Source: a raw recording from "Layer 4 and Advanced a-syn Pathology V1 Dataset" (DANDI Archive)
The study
Alpha-synuclein preformed fibrils, which seed Lewy-like aggregates, were injected into mouse primary visual cortex (V1). Neuronal calcium was then imaged there in vivo, in layer 4 at 3-6 months and, in another mouse line, at 11-13 months.

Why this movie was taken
It is one of many runs collected to follow V1 activity after injection; it was not chosen for its content. It is a spontaneous activity run (not a visual stimulation run) in live Scnn1a-Cre:GCaMP8s mouse 1778, 3 months after injection, 300 µm deep. The file does not say whether this mouse got fibrils or was a control. Two-photon imaging shows GCaMP8s, mainly in layer 4 excitatory neurons; it brightens when they fire and does not label aggregates. Left: fluorescence, fixed contrast. Right: same field, dF/F above each pixel's 30th percentile in this clip, 0% (black) to +114% (white); fine speckle is noise, embossed edges are tissue motion. The clip is 59.6 s, 150 frames, 0.4 s apart, each averaging 4 raw 10 Hz frames, so faster events are blurred. It covers raw frames 1487-2086 of 3000, rigidly aligned and smoothed. Spatial scale not recorded; orientation may be rotated or mirrored.

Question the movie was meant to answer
What spontaneous activity do labelled V1 neurons show, which cells change brightness, when, and how are any changes distributed in space and time?

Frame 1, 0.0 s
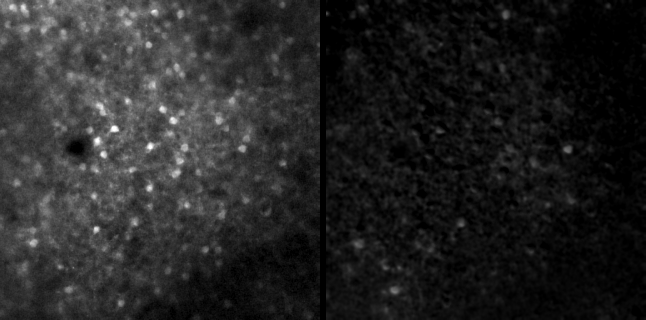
The layer 4 network is near its quiet baseline as the clip opens, with only a few scattered neurons carrying raised calcium. These are mainly excitatory cells of the layer that receives much of V1's thalamic input and passes it on, largely to layer 2/3. When one fires, calcium enters through voltage-gated channels, binds GCaMP8s and brightens the soma; pumps and buffers then clear it. With no visual stimulation run, firing should come from ongoing thalamic drive, recurrent excitation and arousal state, with unlabelled inhibitory cells restraining its spread.

Compact somata stand out from a diffuse haze, probably dendrites, axons and out-of-focus cells. The round, unlabelled hole beside one bright cluster is probably a penetrating blood vessel. Bright somata are not necessarily active: many in that central group show little dF/F, so their brightness probably reflects high indicator expression or steady calcium. Modest rises instead mark isolated cells, including one to the side of the central group and another near the lower margin, with no shared surge across the neuropil.

The recording tests whether firing stays sparse or becomes synchronous. Fibril-seeded alpha-synuclein could alter that balance, but this animal's treatment is unknown and aggregates are unlabelled, so activity alone cannot show pathology.

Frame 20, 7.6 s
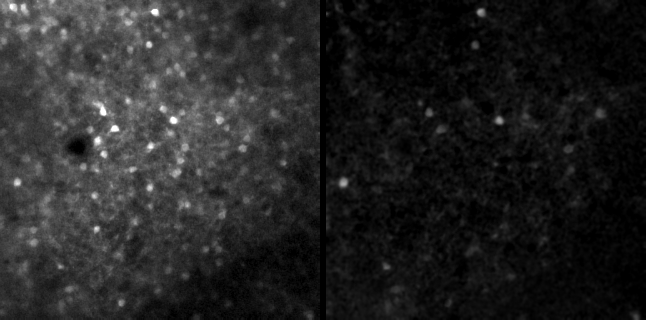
The layer 4 network first falls quieter, then one neuron fires a strong burst and activity passes to other scattered cells. By 2.0 s almost no cell is above its reference level and the diffuse neuropil signal is about a quarter below its typical level, so the opening was well above the floor. A neuron right of the central cluster starts rising by 2.8 s and is intensely bright at 4.0 s, and its proximal dendrites light up too, probably because back-propagating spikes open calcium channels there. Over the same 2 s the neuropil climbs by more than 40% from its floor; it falls most of the way back by 5.6-6.0 s and rises again by 6.4-6.8 s. Steady bright somata change much less over their surroundings, so brief shared input or arousal is plausible, though slight axial tissue motion could contribute.

That soma dims progressively but is still raised at 7.6 s. GCaMP8s usually decays faster after a few spikes, so dwindling firing or slow calcium clearance probably prolongs it. A neuron at the far-left margin rises by 5.2 s, dips, then brightens again, suggesting a second bout. Cells near the vessel and at the upper margin are now active as well. These staggered, separated responses show no orderly wave, consistent with sparse recruitment.

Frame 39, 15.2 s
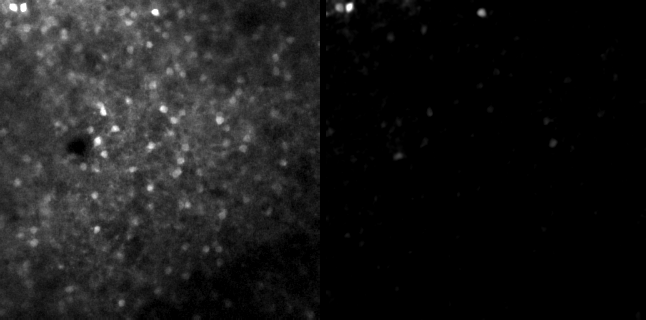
The layer 4 network passes through repeated brief, widespread rises, then quiets to a few persistently active neurons. At 8.8 and 9.6 s weak calcium signal spreads through the neuropil while several scattered somata brighten; most of this is gone by 10.8-11.2 s. An equally strong rise returns at 12.0-12.4 s and collapses by 13.2 s, and a smaller one follows at 14.8 s. Shared thalamic or recurrent input, or an arousal change, could do this, although the embossed texture means tissue motion contributes.

Individual neurons keep separate schedules. The earlier bursting cell is only weakly raised by 10.0 s and the far-left cell is near baseline by 12.0 s, whereas the upper-margin neuron strengthens and remains raised at 15.2 s, probably through repeated spiking. Two neighbouring neurons in the upper-left corner brighten together from 12.0 s, within the shared rise, and stay bright after it falls; another, above and right of the vessel, brightens at the same time but fades within about 2-3 s. Shared input or a mutual connection could explain the pairing; one episode cannot distinguish them. A recurring signal on the vessel's rim may be a cell there, or slight vessel movement.

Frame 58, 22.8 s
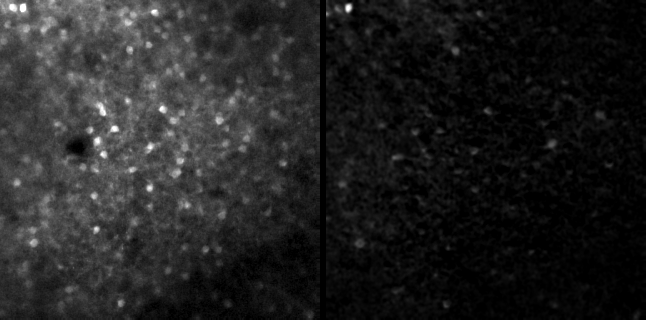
The layer 4 network settles into its quietest stretch since early in the clip, broken by brief rises that are strongest on the vessel side. The upper-margin neuron loses its calcium signal gradually, with a trace left at 17.6 s and almost none by about 20 s, and few other cells stay raised until then. A broad neuropil rise then flashes across the upper-left half at 21.2 s and is mostly gone by 21.6 s; a weaker one spans more of the field at 22.8 s, joined by several scattered somata. Shared input or an arousal change could drive them, though their mottled, edge-like texture makes tissue motion a strong alternative.

The upper-left pair separates: one neuron fades after 16.4 s while its neighbour stays strongly raised throughout, and the first brightens again only briefly at 21.2 s and from 22.8 s. This weakens the idea of tightly coupled firing. GCaMP8s normally decays too fast for one burst to last this long, so the persistent cell is probably firing repeatedly or clearing calcium poorly.

A neuron right of centre, active at 15.2 s, goes quiet and returns by 21.6 s, alongside one at the far left; another, lower left, follows by 22.8 s.

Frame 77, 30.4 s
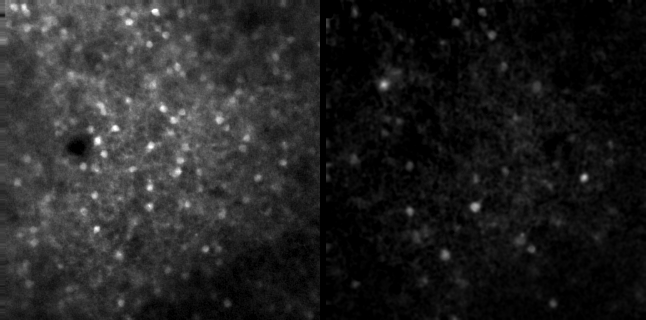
The layer 4 network drops to near silence at 24.0 s, then enters its most sustained active spell so far, with different neurons taking turns. A soma on the vessel's rim fires a strong burst by 25.2 s, with faint signal in thin processes below it, and has largely decayed by 28.0 s. This favours a cell over vessel movement as the source of at least this rim signal. A neuron right of the central group and one near the lower-left margin rise from 25.6 s and peak at 26.4-26.8 s; a cell up and left of the vessel joins them at 26.4 s and holds its calcium through 30.4 s. Many cells rise modestly at 28.0 s, and from 28.8 s a lower-central neuron and a right-sided one are bright and remain so at 30.4 s.

The persistent upper-left neuron begins to fade at about 26 s and is nearly quiet by 28.0 s, so its raised calcium was reversible, consistent with repeated firing ending; its partner flickers back at 23.2-23.6 s.

Neuropil stays weakly raised but patchy from 24.8 s, while the tissue blurs in bouts at 24.4-25.2, 26.8-27.6 and 28.4 s. An arousal change with body movement could explain both recruitment and tissue shifts, though motion itself may mimic some neuropil signal.

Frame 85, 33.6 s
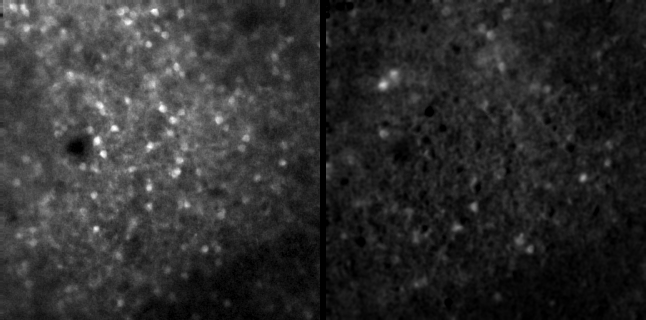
The layer 4 network's broad activity ends abruptly, then another widespread rise begins in which neuropil changes more than most somata. Neuropil signal is largely gone by 30.8 s and falls to about a fifth below its typical level by 31.2 s. The lower-central neuron and the one up and left of the vessel dim more gradually and still stand out above their surroundings at 32.0 s, consistent with firing slowing and calcium being cleared. A right-sided neuron also stays clearly above its surroundings throughout, so it probably still fires occasionally.

By 33.2 s neuropil brightens across most of the field, and the neuron up and left of the vessel rises again with its immediate neighbour, both stronger at 33.6 s. Shared input or a connection could explain this pairing. A diffuse patch above the central group also strengthens, perhaps from dendrites or axons.

Many central somata instead appear as dark spots in dF/F, and several look dimmer in the fluorescence. Neuropil input without local spiking could spare somata, but dimming them suggests tissue shifted in depth, so the broad rise is probably at least partly movement.

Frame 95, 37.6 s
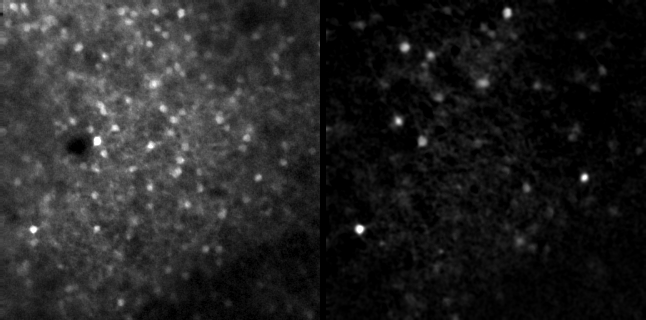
The layer 4 network recruits a new set of scattered neurons, and their firing outlasts the broad neuropil rise. The pair up and left of the vessel fades first, one cell by 34.4 s and the other more slowly, so the two again separate. A neuron to their upper right then fires strongly at 34.4-34.8 s and dims gradually. By 36.4 s, somata on and just above the vessel rim, above the central group and near the lower-left margin are active.

Tissue movement smears the cells at 35.6 and 36.8 s, so the mouse is probably moving. Arousal linked to that movement could be recruiting neurons, although the motion itself creates much of the embossed signal. At 37.6 s the tissue is sharp again and neuropil is near baseline, yet several somata remain raised, which supports real firing. The lower-left neuron, building since about 35.6 s, surges to become the brightest, and the weakly active right-sided neuron also strengthens, suggesting more spiking in each.

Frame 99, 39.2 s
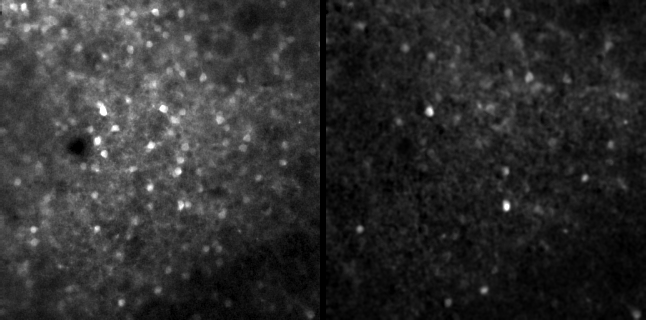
The layer 4 network hands activity to another set of neurons, then another widespread rise begins. The right-sided and lower-left neurons dim after 37.6 s, the right-sided one first and the lower-left one within about a second, as do the active cells near the vessel and along the upper field. This fits firing that stops or slows while calcium is pumped out. As they fade, a neuron below and right of the central group brightens by 38.0 s and stays strongly raised through 39.2 s, probably from repeated spiking. A lower-margin cell that rises with it soon decays, and a second nearby follows at 38.8 s. At the top of the central group, up and right of the vessel, another soma builds from 38.0 to 39.2 s, suggesting accumulating spikes.

Neuropil is nearly silent at 38.4 s, then rises by 38.8 s and more at 39.2 s, most clearly toward the upper right, where several somata brighten modestly. Somata stay sharp and even the steady ones brighten in step, which argues against blurring by movement; shared synaptic input or arousal is plausible, though a small depth shift or an overall brightness change remains possible.

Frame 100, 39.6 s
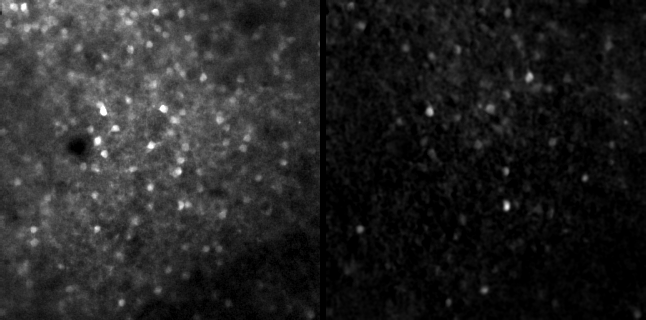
The widespread rise subsides by about half within one 0.4 s step, while a handful of layer 4 neurons keep their calcium raised. Neuropil falls across the field, including the upper right where it was strongest, but stays above its level of a second earlier. GCaMP8s can decay this fast after weak activity, so a brief shared input ending would fit, although a small depth shift reversing would look similar.

Individual somata do not simply follow that drop. The upper-right neuron brightens slightly, and a soma well to the right of the central group's top cell stands out more clearly as its surroundings darken, so both probably spiked during or just after the rise. The neuron below the central group and the top cell dim a little but stay strongly raised, suggesting continued or only recently ended firing. The right-sided and lower-margin neurons continue to decay. The shared event therefore leaves sparse, cell-specific activity rather than synchronous firing.

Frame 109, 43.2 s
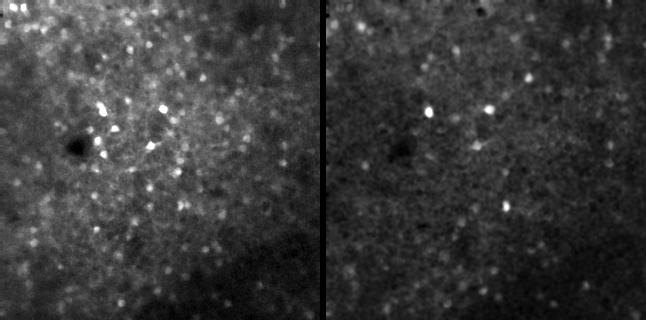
A small set of layer 4 neurons holds its calcium up for several seconds while two widespread rises pass around it, the second the strongest so far. The soma well to the right of the central group's top cell jumps by 40.8 s and stays high, and the top cell itself strengthens to its brightest at 43.2 s. Both are probably spiking repeatedly. The upper-right neuron fades slowly, while the one below the central group remains raised.

Around 40.8 s, neuropil and thin processes near the vessel brighten as an upper-field soma bursts, then neuropil is low by 41.6-42.0 s. Those processes may be active dendrites, or ones shifted into focus. By 43.2 s neuropil rises almost field-wide to about a fifth above its typical level, with little embossing and with steady somata brightening nearly in step. That favours shared synaptic input or arousal over blurring, though a small depth shift or an overall brightness change remains possible. A central soma active at 40.8 s returns with a process beside it, suggesting a second bout reaching a proximal dendrite.

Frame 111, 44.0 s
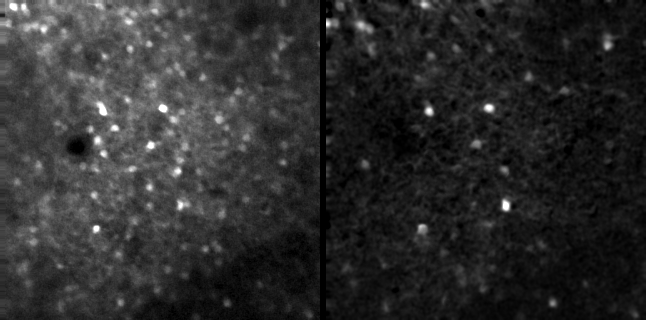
The broad rise that peaked at 43.2 s falls by nearly half within 0.8 s, while separate layer 4 neurons keep firing or newly join. Neuropil is still raised at 44.0 s, and the top cell of the central group, the soma well to its right and the neuron below the group all stay strongly raised, the first dimming slightly. Their calcium does not simply follow the shared rise, and repeated spiking probably sustains it.

A neuron below the vessel appears at 43.6 s and strengthens by 44.0 s, while one near the lower margin also rises and an upper-right cell brightens. An upper-field soma fades steadily, as expected when firing stops and calcium is cleared.

The central soma loses its adjacent process at 43.6 s and stays weaker. Ended firing could explain this, but dark spots and embossing appear at the same time, so tissue probably moved. That weakens the earlier dendritic reading, and makes the upper-left brightening hard to interpret.

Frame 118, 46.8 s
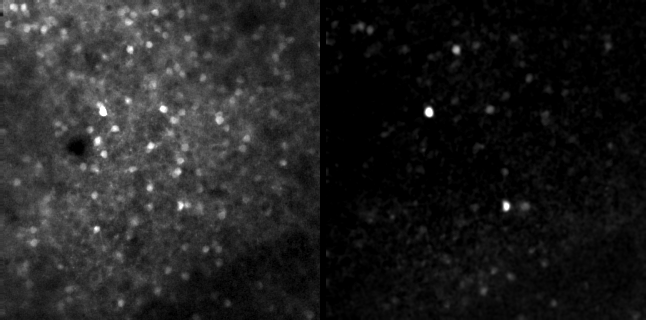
The layer 4 network contracts to very sparse activity, with two neurons staying strongly active while their neighbours fall quiet. The soma well to the right of the central group's top cell is still bright at 44.4 s but weak by 45.6 s and keeps dimming, consistent with its long spell of spiking ending and calcium being cleared. The neuron below the vessel fades within about a second. An upper-field soma bursts at 44.4 s, dips, then stays raised through 46.4 s before fading, probably with further spikes.

The neuron at the top of the central group dips at 44.8-45.2 s, around when dark spots and embossing signal tissue movement, then regains at least its earlier level from 45.6 s, suggesting renewed firing. The neuron below the group stays raised, and its immediate neighbour joins by 45.6 s, peaks near 46.0 s and fades. Such separate time courses argue against tightly coupled firing.

Neuropil rises again at 44.8 s, partly through movement, and is near silent by 46.8 s. The upper-left brightening largely disappears as the tissue steadies, so much of it was probably motion.

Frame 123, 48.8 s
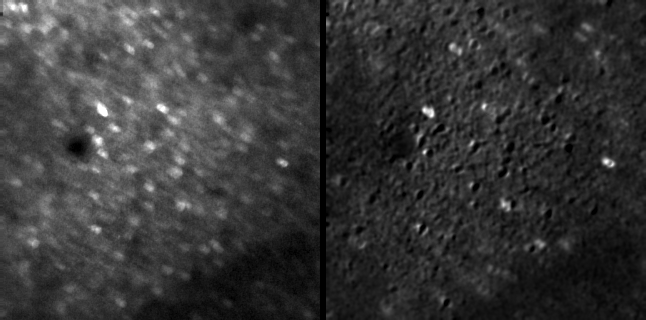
The layer 4 network stays near silent until 47.6 s, then enters another widespread rise that begins before obvious tissue movement. Neuropil lifts at 48.0-48.4 s while somata remain sharp and the steady ones brighten by about the same fraction, so shared synaptic input or rising arousal is plausible, perhaps just ahead of body movement. At 48.8 s cells smear diagonally and acquire bright-dark edges, so much of the added texture then is motion.

The neuron at the top of the central group stays strongly raised through 48.4 s, probably by repeated spiking, while the one below the group dims gradually and its neighbour fades away. A lower-right neuron appears at 47.2 s and strengthens at 47.6 s, before the neuropil rise; a cell beside it follows at 48.0-48.4 s. Near the right margin, another neuron builds from 48.0 s and is brightest at 48.8 s. Its rise began in sharp tissue, which supports real firing, though smearing makes the final size uncertain.

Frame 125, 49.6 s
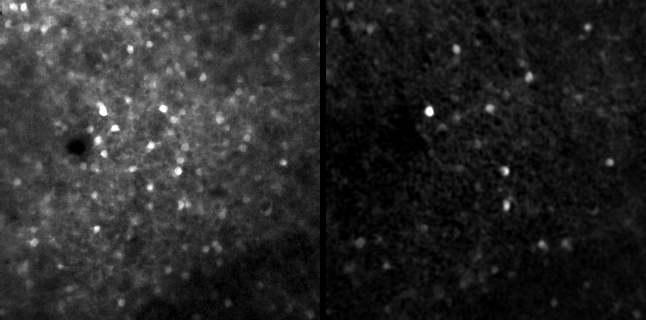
The widespread rise eases as the tissue steadies, leaving a sparse set of layer 4 neurons still active. Neuropil falls by about half from 48.8 to 49.6 s, most fully around and below the vessel, and stays faintly raised elsewhere. At 49.2 s many somata are dark spots with bright rims, so a brief depth shift accompanied the movement, and part of the drop is probably the tissue returning to place rather than synaptic input ending.

The neuron at the top of the central group remains the strongest, compact and bright once sharp, which supports continued spiking. Two somata, one above the other and below and right of that group, become clearer and brighter by 49.6 s. The lower is the long-active neuron below the group regaining its earlier signal after the blur; the upper rises sharply, and an upper-field cell to the upper right of the group's top cell newly brightens, so movement-linked arousal may have recruited these two. The right-margin neuron instead dims from 48.8 s, consistent with a short burst followed by calcium clearance. The two lower-right neighbours stay modestly raised, so their activity outlasts much of the shared rise.

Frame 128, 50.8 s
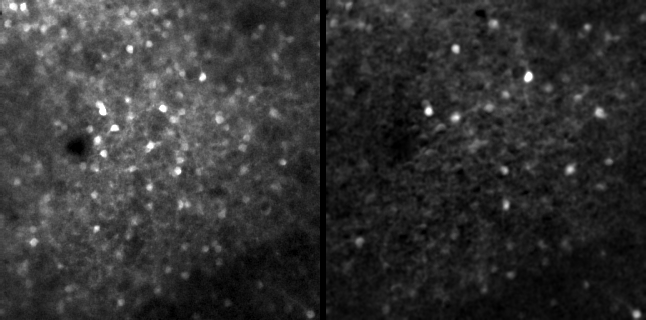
The layer 4 network shifts activity to a partly new set of neurons as another widespread rise builds. The upper-field cell that had just appeared brightens at every step and is strongest at 50.8 s, when a thin process below it also shows signal. Accumulating spikes that invade a dendrite would explain this, though a small depth shift could also reveal the process.

Two right-sided neurons emerge faintly by 50.0 s and strengthen mainly at 50.8 s, while a soma just right of the central group's top cell builds through these steps. A lower-right corner cell joins only at 50.8 s. Meanwhile the top cell dims slightly, and the two stacked somata and the lower-right neighbours fade, consistent with slowing firing and calcium clearance.

Neuropil lifts from 50.4 s, after several of these somata began rising. Their growth may reflect building shared input or arousal, but streaky texture around the centre means tissue movement contributes to the diffuse signal.

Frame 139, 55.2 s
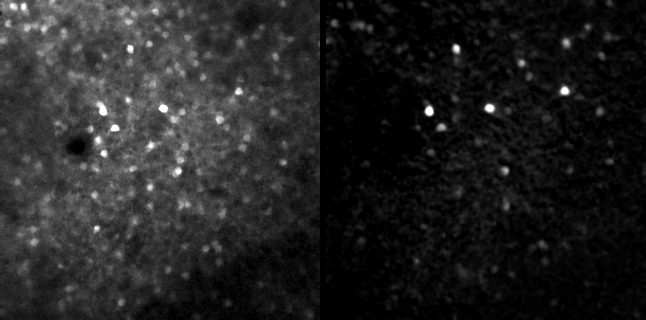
The layer 4 network sustains its broad rise for about 4 s, longer than most earlier ones, then falls nearly silent by 55.2 s as a partly new set of neurons keeps firing. Neuropil is strongest around 52.4-52.8 s, with somata sharp and steady ones brightening too, so shared input or arousal is plausible; streaking and dark spots at 54.0 s show that movement contributes as well.

The strong upper-field cell and the two right-sided neurons, which peak near 51.6 s, decay over several seconds, probably as spiking dwindles. A neuron left of the vessel fires only briefly around 52.4 s. The top central cell recovers and stays bright, while a soma to its right builds strongly from 53.6 s and another farther right appears at 54.0-54.4 s, with faint adjacent processes that may be dendrites. Both remain bright after neuropil collapses, which supports local spiking. An upper-field neuron that had faded surges again from 54.8 s, suggesting a second bout.

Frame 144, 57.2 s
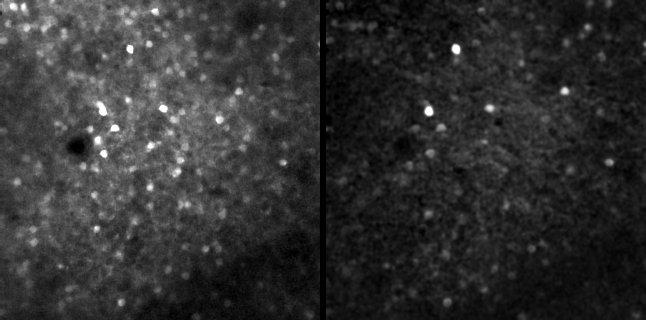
The layer 4 network reaches a local neuropil low at 55.6 s, deepest on the vessel side, then lifts unevenly into another broad rise while a few neurons follow their own schedules. Neuropil edges up at 56.0 s, slips back at 56.4 s and is clearly raised by 57.2 s, most around and right of the central group. Most somata stay sharp and steady ones brighten by a similar fraction, so shared input or arousal is plausible, but fine streaks and a dark spot near the centre mean some movement contributes.

The upper-field neuron strengthens by 56.0 s and then holds at the top of the display range, supporting its second bout, and the top central cell holds its calcium; both are probably spiking repeatedly. The soma to the latter's right holds until 56.0 s and then dims, as if firing is ending, whereas the one farther right fades until about 56.4-56.8 s, then recovers with the neuropil. A cell below the central group decays, another lower down peaks briefly around 56.0 s, and a right-margin neuron emerges by 56.8-57.2 s.

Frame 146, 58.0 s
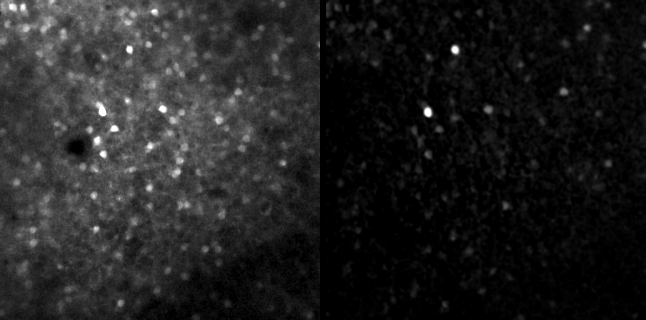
The latest widespread rise collapses, leaving two layer 4 neurons strongly active and their neighbours fading. Neuropil is still clearly raised at 57.6 s, only a little lower than before, then drops to near baseline across the field within one 0.4 s step. Shared input ending, with GCaMP8s quickly releasing calcium after weak activity, would fit this. However, faint upper-left somata and a cell beside the vessel become more distinct as the neuropil falls, so a small depth shift may have added to the drop.

The top central cell and the upper-field neuron stay strongly raised, the latter perhaps just past its peak, so repeated spiking probably sustains them independently of the shared rise. The soma to the top cell's right keeps dimming, and the one farther right loses its recovery along with the neuropil, so that recovery was probably partly diffuse background. The right-margin neuron fades too, consistent with a short bout, while the neuron below the central group remains weakly raised.

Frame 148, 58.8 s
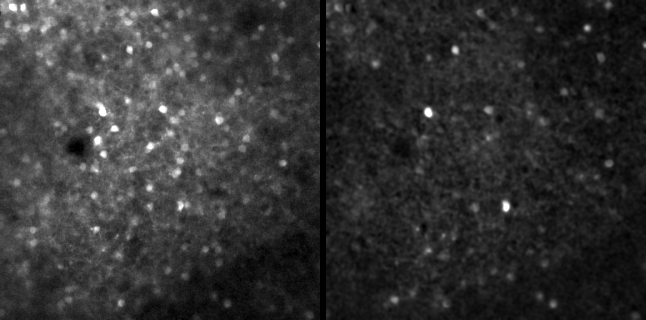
Another widespread rise starts in the layer 4 network as the neuron below the central group fires its strongest burst since about 46 s. That soma, only faintly raised at 58.0 s, brightens at 58.4 s and surges by 58.8 s, as expected if spikes accumulate faster than calcium is cleared. Its rise far exceeds the local neuropil change, so local spiking is the likeliest source.

Neuropil lifts at 58.4 s and more at 58.8 s while compact somata stay sharp, consistent with returning shared input or arousal. However, dark spots appear beside small bright ones, and the faint somata near the vessel fade again as neuropil rises, so a small depth shift probably contributes.

The top central cell stays strongly raised, whereas the upper-field neuron dims, suggesting that its second bout is winding down. An upper-right neuron flares at 58.4 s and is already dimming by 58.8 s, and several lower-margin cells rise modestly by 58.8 s, so recruitment remains scattered.

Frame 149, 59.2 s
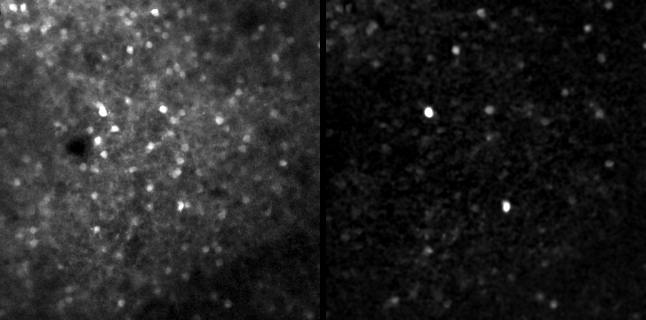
The widespread rise falls by more than half within one 0.4 s step, while the layer 4 neurons that were firing hardest keep their calcium high. Neuropil dims field-wide, as could happen if shared input ended. However, the faint upper-left somata return and the small dark spots fade as it falls, repeating the pattern at 58.0 s, so a small reversing depth shift probably contributes.

The top central cell and the newly bursting neuron below the central group remain compact and strongly raised, which supports local spiking in both. They are at the top of the display range, so a further rise could be hidden. The latter's weak neighbour nearly vanishes with the neuropil, so much of its signal was probably diffuse background. The upper-field neuron and the soma right of the top cell stay moderately raised, while the upper-right and lower-margin cells dim. Sparse, cell-specific activity again outlasts a brief shared rise.

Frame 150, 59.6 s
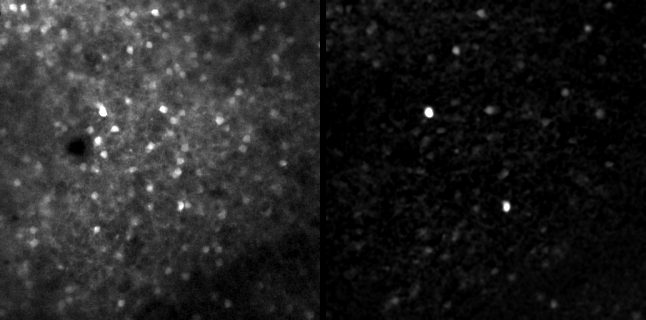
The layer 4 network stays quiet in the clip's last 0.4 s, with no new recruitment and activity still carried by two strongly raised neurons. The top central cell and the neuron below the central group both remain at the top of the display range, so continued spiking is likely. Both look very slightly smaller as the whole field dims a little, and neither has lost brightness relative to its surroundings, so this step does not show that either burst is ending.

The other active cells mostly keep fading: the upper-field neuron, the soma right of the top cell and the upper-right neurons all dim a little, consistent with firing that has slowed or stopped. Neuropil stays low, so the last rise does not rebound. Faint streaks beside the vessel and around the central somata suggest slight tissue movement, which could account for some of these small changes, including the renewed weakening of the upper-left somata.

